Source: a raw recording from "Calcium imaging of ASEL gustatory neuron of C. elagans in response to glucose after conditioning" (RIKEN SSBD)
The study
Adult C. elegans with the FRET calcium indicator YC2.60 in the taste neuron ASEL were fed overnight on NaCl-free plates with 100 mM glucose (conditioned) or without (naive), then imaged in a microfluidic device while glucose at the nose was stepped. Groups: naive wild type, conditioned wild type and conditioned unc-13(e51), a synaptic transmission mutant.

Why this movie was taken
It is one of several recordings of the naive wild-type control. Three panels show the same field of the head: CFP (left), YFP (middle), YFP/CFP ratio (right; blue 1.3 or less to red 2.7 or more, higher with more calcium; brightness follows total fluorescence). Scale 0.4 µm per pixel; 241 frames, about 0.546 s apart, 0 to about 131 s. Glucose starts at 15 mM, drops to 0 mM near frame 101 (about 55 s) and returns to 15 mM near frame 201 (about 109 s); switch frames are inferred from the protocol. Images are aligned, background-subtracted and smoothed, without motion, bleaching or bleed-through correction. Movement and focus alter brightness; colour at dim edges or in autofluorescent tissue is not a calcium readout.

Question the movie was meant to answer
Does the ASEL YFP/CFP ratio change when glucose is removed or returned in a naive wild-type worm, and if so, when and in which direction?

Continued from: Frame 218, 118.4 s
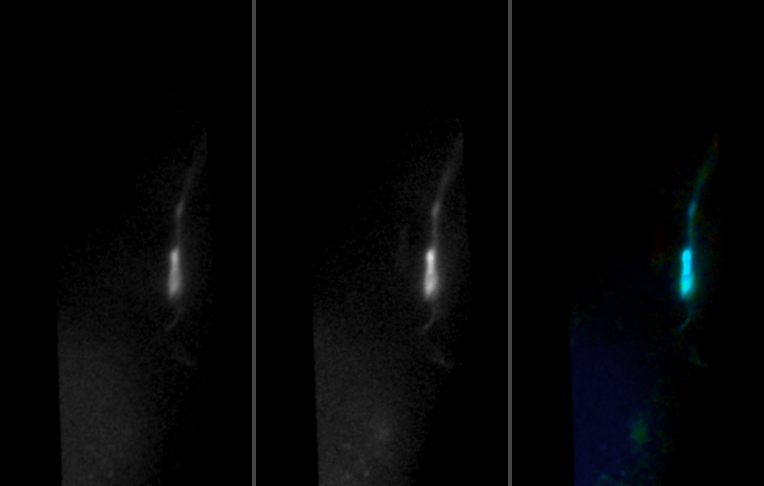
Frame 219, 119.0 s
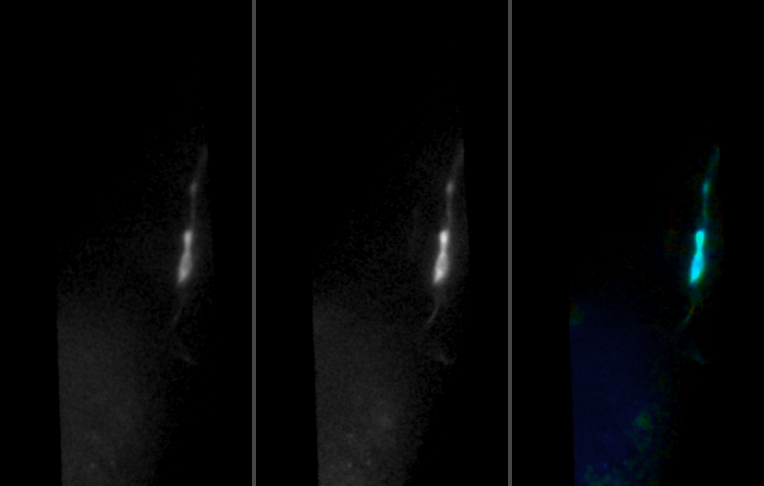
ASEL stays in its low-calcium state while the head jerks noseward within one sampling interval, about 10 s after the inferred glucose return. Most of the soma remains near a ratio of 1.6 to 1.7. Its dendrite end reads slightly higher, but by no more than earlier flicker, and CFP and YFP show no clear opposing change. Calcium entry is probably still weak and close to balanced by clearance.

The low ratio survives this reversal of the preceding retreat, which strengthens the view that the fall by 118.4 s was mainly a loss of calcium rather than an effect of position, though bleaching could still contribute.

The dendritic swelling advances most, the soma about two-thirds as far, and the far end of the process behind hardly at all, so the process looks straighter. Body-wall muscle is probably moving and stretching the head tissue, while tilt may add to the soma's slimmer waist. High readings along that dim process probably reflect motion mismatch, not axonal calcium entry.

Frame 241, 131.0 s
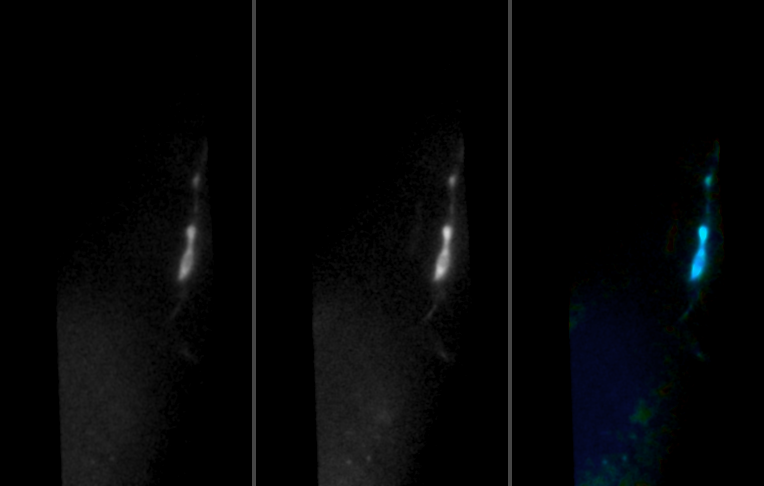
ASEL sinks to its lowest calcium level of the recording and stays quiet to the end, about 22 s after the inferred glucose return. The soma ratio slips from about 1.7 at 119.0 s to roughly 1.5 to 1.6 by 125.0 to 127.2 s, then barely changes. The proximal dendrite falls a little too, and the lower middle of the soma, perhaps the nucleus, often reads lowest. The head draws back and then advances again, but at 131.0 s the soma lies slightly further noseward than at 119.0 s and still reads lower, so position does not explain the fall.

Calcium entry is probably weak, with clearance and slow YC2.60 release completing the decay, though cumulative YFP bleaching could account for part of so small a drop.

Glucose return therefore evokes no visible rise. This quiet spell outlasts the one near 33 s. Three other naive worms also fall to low calcium after glucose returns and end there, which favours suppression by glucose, but in this worm alone a pause between spontaneous bouts would look the same. The jump at glucose removal, shared by those worms, is probably a true OFF response.

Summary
ASEL senses the environment through a ciliated dendrite. Depolarization probably opens voltage-gated channels, and YC2.60 reports the calcium that enters. In this naive worm ASEL was active without any known stimulus. In constant 15 mM glucose, its soma ratio rose from 1.7 to 2.3 at 11–12 s, fell to 1.6–1.7 by 33–36 s, then climbed in steps to 1.8, 2.1 and, by 53 s, 2.2. At the inferred glucose removal (55 s) it jumped within about two seconds to its largest peak, 2.6 at 56.8–60 s, then fell to 2.2 by 70.4 s. Further bouts peaked near 2.3 at 82 s and 95 s without a known step. Calcium declined to 1.8 by 106 s, did not rise at glucose return (109 s), and fell to 1.5–1.6 by 125–131 s. CFP dimmed while YFP stayed bright or brightened at major peaks, and the dendrite generally followed, supporting real calcium changes. Clearance probably produced the falls. Sudden head shifts, probably muscle-driven, barely altered the ratio.

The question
Yes for removal, less clearly for return. The ratio increases at glucose removal, from a flat 2.2 at 54.6 s to 2.5 at 55.7 s and 2.6 by 56.8 s, the fastest rise in the recording. It decays while glucose is still absent. ASEL was already active, so this worm alone could not exclude a spontaneous bout, but three other naive worms jump at the same moment, by 1.1 to 1.75 ratio units. A transient OFF response is therefore the best reading, small here perhaps because the neuron started high. A glucose-conditioned wild type and a glucose-conditioned unc-13 worm (one each) jump then too, so neither the naive state nor normal synaptic release seems to be required. Glucose return evokes no rise: the ratio stays near 1.8 through 114.1 s, then falls to 1.65 by 118.4 s and 1.5–1.6 by 131.0 s. The other naive worms also fall to low levels after return, two from a high level within about 2 s of the switch, which suggests suppression by glucose; in this worm the fall is late and could be ordinary decay, with some bleaching. Switch times are inferred, and flow or osmotic effects of the switch are untested, although the two switches have opposite effects.

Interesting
1. ASEL fires repeated calcium bouts, at about 11, 37–53, 82 and 95 s, without a known glucose step. Two other naive worms and the unc-13 worm also fire bouts in constant glucose, so they may be intrinsic or peptide-driven rather than dependent on normal synaptic transmission. I am confident they occur, less so of their source. Test: long recordings in constant flow, varying excitation light, in naive wild type, unc-13 and unc-31 (impaired dense-core vesicle release).

2. ASEL's quiet spell at the end is the longest and lowest seen. Returned glucose may suppress activity rather than trigger a response. Confidence is moderate, because other naive worms also end low, but here activity was already falling and bleaching may contribute. Test: glucose returns at random times, mock switches and osmotic controls, comparing bout rate and including a bleaching correction.

3. The soma's lower middle reads about 4–5% lower than its dendrite end at low and high calcium alike, and its changes show no delay at half-second sampling. It may be the nucleus, but a fixed offset of the sensor or the optics fits better than nuclear calcium lagging behind the cytoplasm. Confidence is moderate. Test: confocal imaging with a nuclear marker and separate nuclear and cytoplasmic calcium sensors.

